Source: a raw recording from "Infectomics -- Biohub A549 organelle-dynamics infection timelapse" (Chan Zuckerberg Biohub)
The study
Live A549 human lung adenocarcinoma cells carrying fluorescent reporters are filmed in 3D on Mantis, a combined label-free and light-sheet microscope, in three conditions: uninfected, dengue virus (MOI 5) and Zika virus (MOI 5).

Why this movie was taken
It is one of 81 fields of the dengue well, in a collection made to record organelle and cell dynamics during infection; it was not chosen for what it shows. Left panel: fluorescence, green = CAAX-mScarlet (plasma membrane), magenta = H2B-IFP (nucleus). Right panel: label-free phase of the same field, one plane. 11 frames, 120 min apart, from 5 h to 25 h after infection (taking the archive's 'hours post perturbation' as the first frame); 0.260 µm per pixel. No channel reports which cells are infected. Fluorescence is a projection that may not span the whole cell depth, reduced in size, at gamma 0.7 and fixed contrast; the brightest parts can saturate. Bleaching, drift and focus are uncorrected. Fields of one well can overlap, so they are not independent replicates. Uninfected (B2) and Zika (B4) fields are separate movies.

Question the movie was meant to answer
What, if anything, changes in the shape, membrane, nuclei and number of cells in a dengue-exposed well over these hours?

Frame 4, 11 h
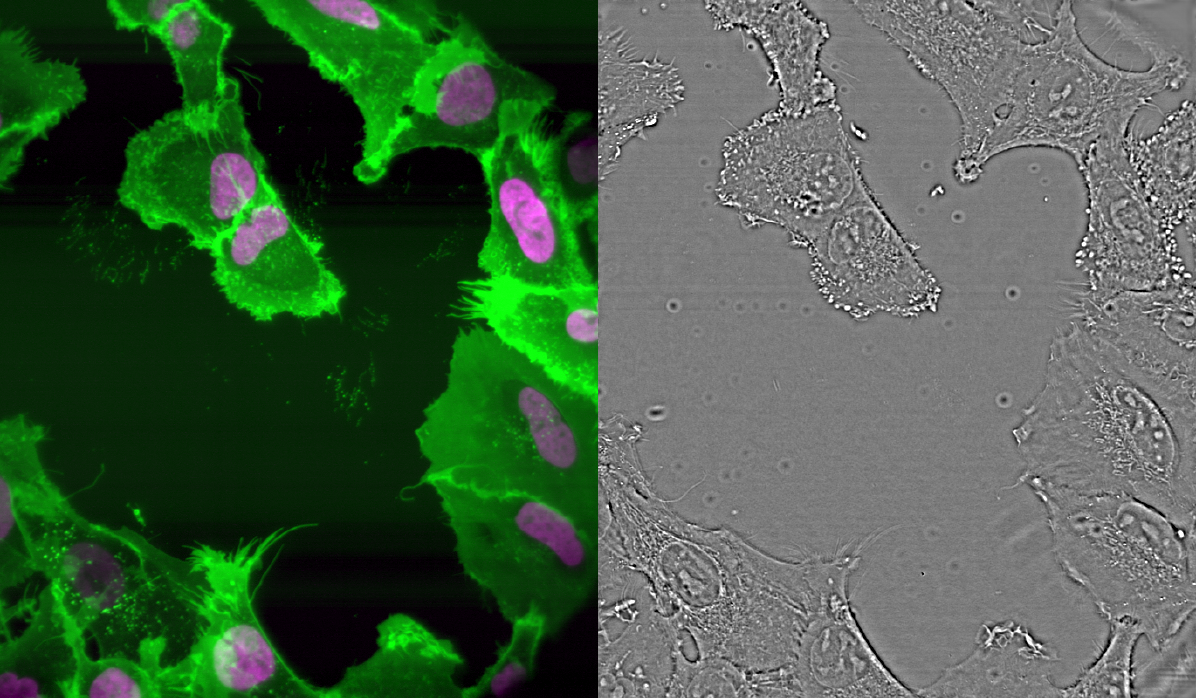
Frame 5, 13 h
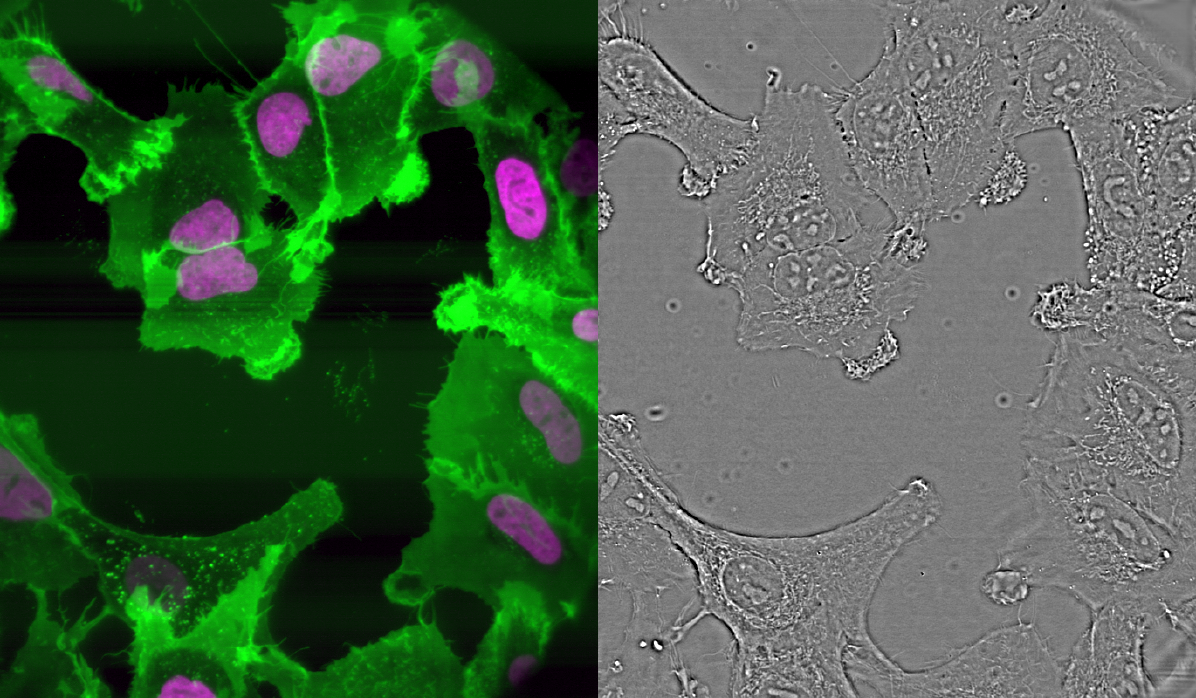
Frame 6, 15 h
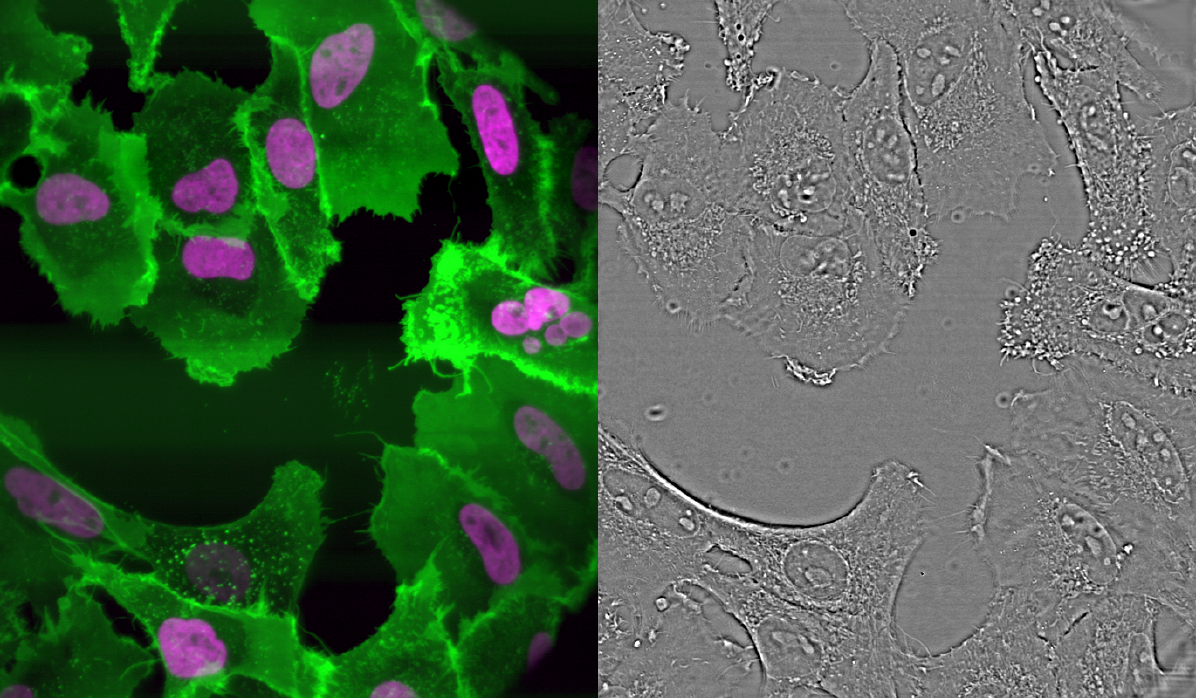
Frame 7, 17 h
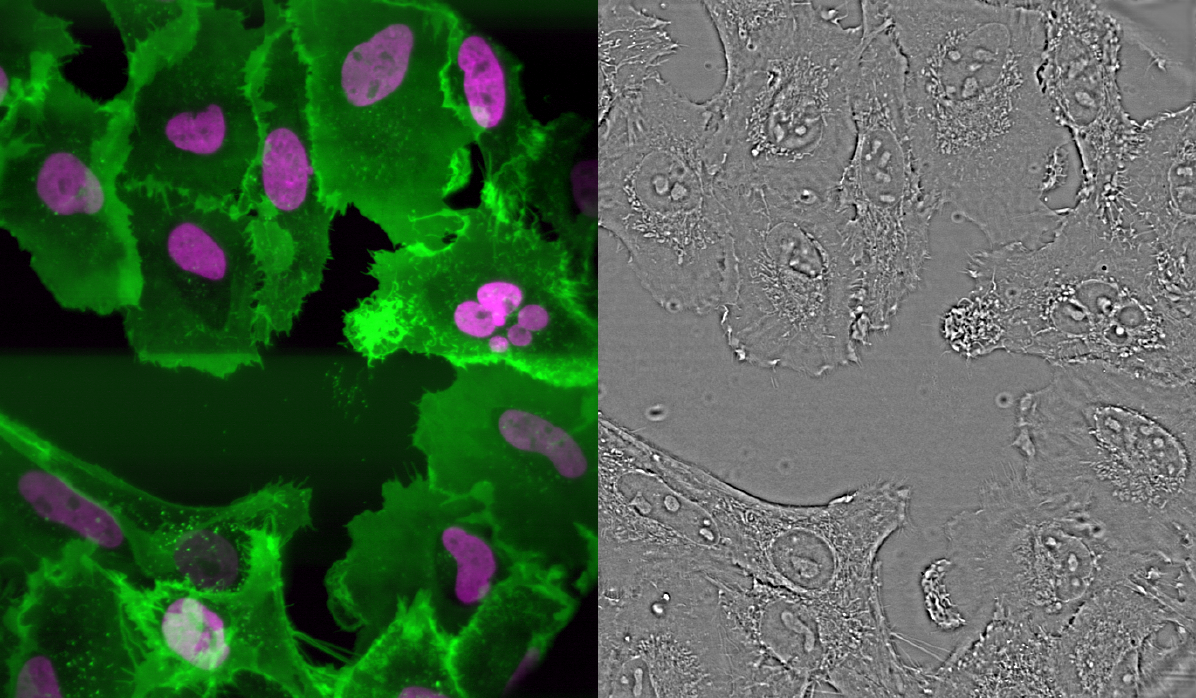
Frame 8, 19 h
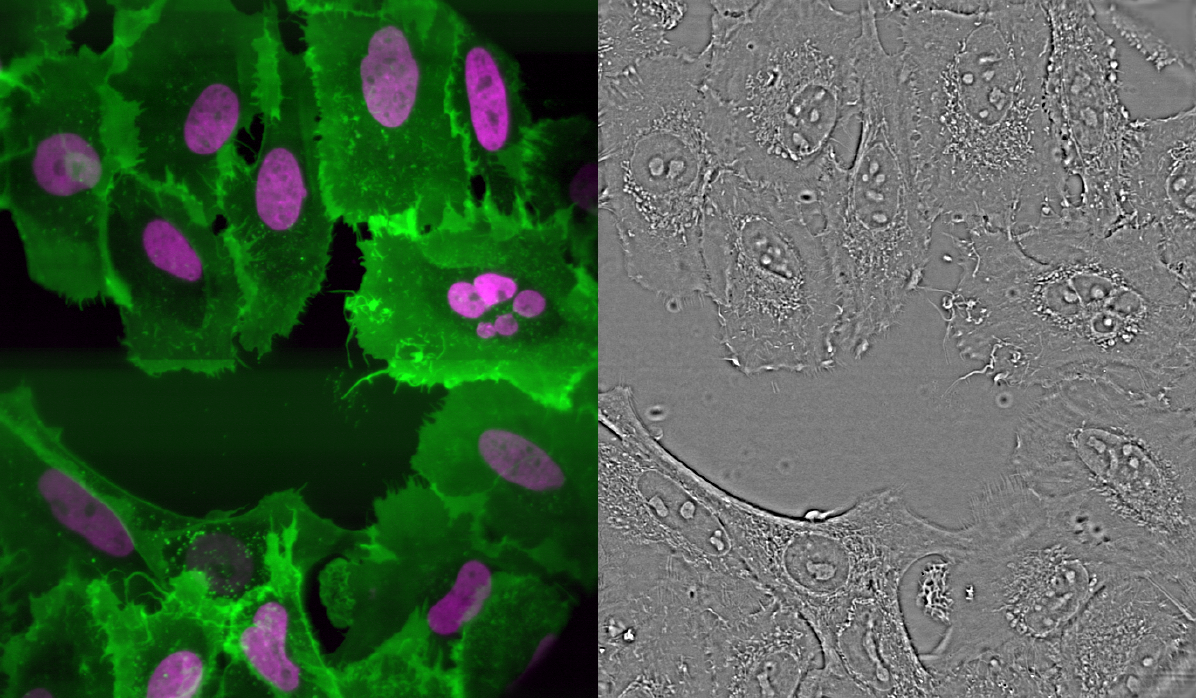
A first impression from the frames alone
Sister cells meet opposite fates: one dies and one survives in a confirmed pair and probably in a second pair. Seen: the daughters that respread by 11 h stay neighbours until 23 h. By 25 h the lower one is blebbed remains, while the upper one is spread, foamy and has a smooth nucleus. In the right-hand cluster, two cells with nearly touching nuclei at 5-7 h separate by 9 h. By 25 h the upper one has died and the lower one is intact. Inference: the second pair may be sisters from a division before filming. Established: in other systems sisters share much of their death-timing state soon after division and then diverge. Discordance about 14 h after division could reflect separate infection, unequal viral load or drift in apoptotic state. Two pairs cannot decide.

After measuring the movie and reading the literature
Of two likely sister cells, one dies first
In a dengue-exposed well, one of two cells that very likely came from the same division had broken up by 25 h while the other was still spread, but this is one pair, the film stops there, and chance would often give such a mismatch.

One pair of cells, very likely sisters, looked different when filming of this dengue-exposed field ended. No test of cause was possible: there is no virus or death marker, nothing after 25 h, and too few pairs to compare sisters with neighbours.

At 9 h a cell is dividing: two rounded bodies joined by a bridge sit in retraction fibres left by one large cell. At 11 h two seamed cells lie nearby, with smaller nuclei holding 0.65 and 0.60 of the parent's H2B. The link is strong but not perfect. The pair moved about 27 um in 2 h, the H2B sums to 1.25-1.5 times the parent's, and one nearby nucleus is not securely matched. After 11 h the identities look continuous. At 25 h the lower cell is blebbed remains while the upper is spread with a smooth nucleus and newly foamy cytoplasm.

The second pair is not established. Its nuclei touch at 5-7 h and its H2B is similar, but random nuclei often match as well, and in two other fields nuclei of separate cells came to touch across a seam without dividing. The survivor is also narrowed.

Across movies, 1 of 4 pairs followed from a filmed division to 25 h was discordant: 1 of 1 here and 0 of 3 elsewhere, where both daughters lived. In this field about 4 of 14 cells were lost in the last 2 h, so a random pair would be discordant with probability 0.44, and the pair was picked because it was discordant. In an uninfected field one of two touching cells died and the other did not.

'Opposite fates' therefore claims more than is seen. One cell was dead before the other by an unknown time. The foam in the upper sister could precede death, but another foamy cell had lost most of its foam 2 h later, so it may also survive. Projection can hide a nucleus, but the blebbed remains in phase show the death independently. The 2 h sampling and the end of the film could turn a small timing gap into an apparent split.

Staggered death cut off by the end of filming is the best explanation, about 0.7. Unequal infection and drift of an inherited state remain possible and untested.

The kind of event is known: about a fifth of sister pairs differ in fate under cisplatin (PMC6299096), and sister deaths have been tracked in A549 under a toxin (PMC6039982). What is left as new is one instance in a dengue-exposed well; the record does not mention it.

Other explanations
(a) Unequal infection of the two sisters, about 0.12. For: dengue well; with a Zika reporter in A549, death falls mainly on reporter-positive cells (PMC5850402). Against: no infection marker; discordant touching cells also occur uninfected.
(b) An inherited death-prone state that drifted apart, about 0.08. For: sister correlation is known in other systems. Against: one pair cannot separate it from (a) or from staggered timing.
(c) The pair are not the two daughters, or identities were swapped, about 0.1. For: 2 h gap with a 27 um move, H2B sum 1.25-1.5 times the parent, one 9 h nucleus not securely matched. Against: the fan, two smaller seamed nuclei, and continuous identities after 11 h.
(d) Separately, for pair 2: not sisters, about 0.5. For: seamed touching nuclei arose without division in two other fields. Against: matched dim H2B.

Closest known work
Nearest: PMC6299096 (opened, matching passages only). Colon cancer cells under cisplatin: sisters share fate (death or survival) about 80% of the time against about 53% if independent, and discordant pairs are modelled. Same: one sister dies, one survives. Differs: drug, not virus; hundreds of pairs. Left as new: one instance in a dengue-exposed well, with no evidence that the virus matters.
PMC6039982 (opened). A549 under yessotoxin: sisters that both die tend to die the same way (23 of 25, 40 of 48, 38 of 53 pairs, my sums from Table 1); the Fig. 14 caption compares their life spans. Differs: toxin, both-dead pairs.
PMC5850402 (opened, matching passages). Zika reporter in A549: death mainly in infected cells. No sister analysis in the passages read.
PMC9640912 (not opened; abstract): live dengue ER reporter. PMC6848270 (not opened; abstract): nonheritable TRAIL resistance. A TRAIL sister-timing paper tried as PMC2858974 was not available.

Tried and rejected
Swap of the dead cell with its left neighbour: rejected, the neighbour is alive with two nucleoli at 25 h. The 9 h bodies as a dying cell: unlikely given the bridge and the respread pair. Foam as a sure sign of imminent death: rejected in one cell. Touching nuclei or matched H2B as proof that pair 2 are sisters: rejected. Clean H2B halving as proof for pair 1: not met. A possible recent pair at lower left at 5-7 h was not followed, so pairs here are selected. Automatic death counts not used because watershed split lobed nuclei and missed dim ones. Projection: it can hide H2B in rounded or blebbed cells, as at 9 h, so a missing nucleus alone does not prove death; the blebbed phase remains and lost cell area do not depend on it, but phase is one plane. Averaging plays no part; the 2 h sampling and the stop at 25 h can by themselves make a small timing gap look like opposite fates. Searches found no direct report in virus infection, weak evidence of absence.

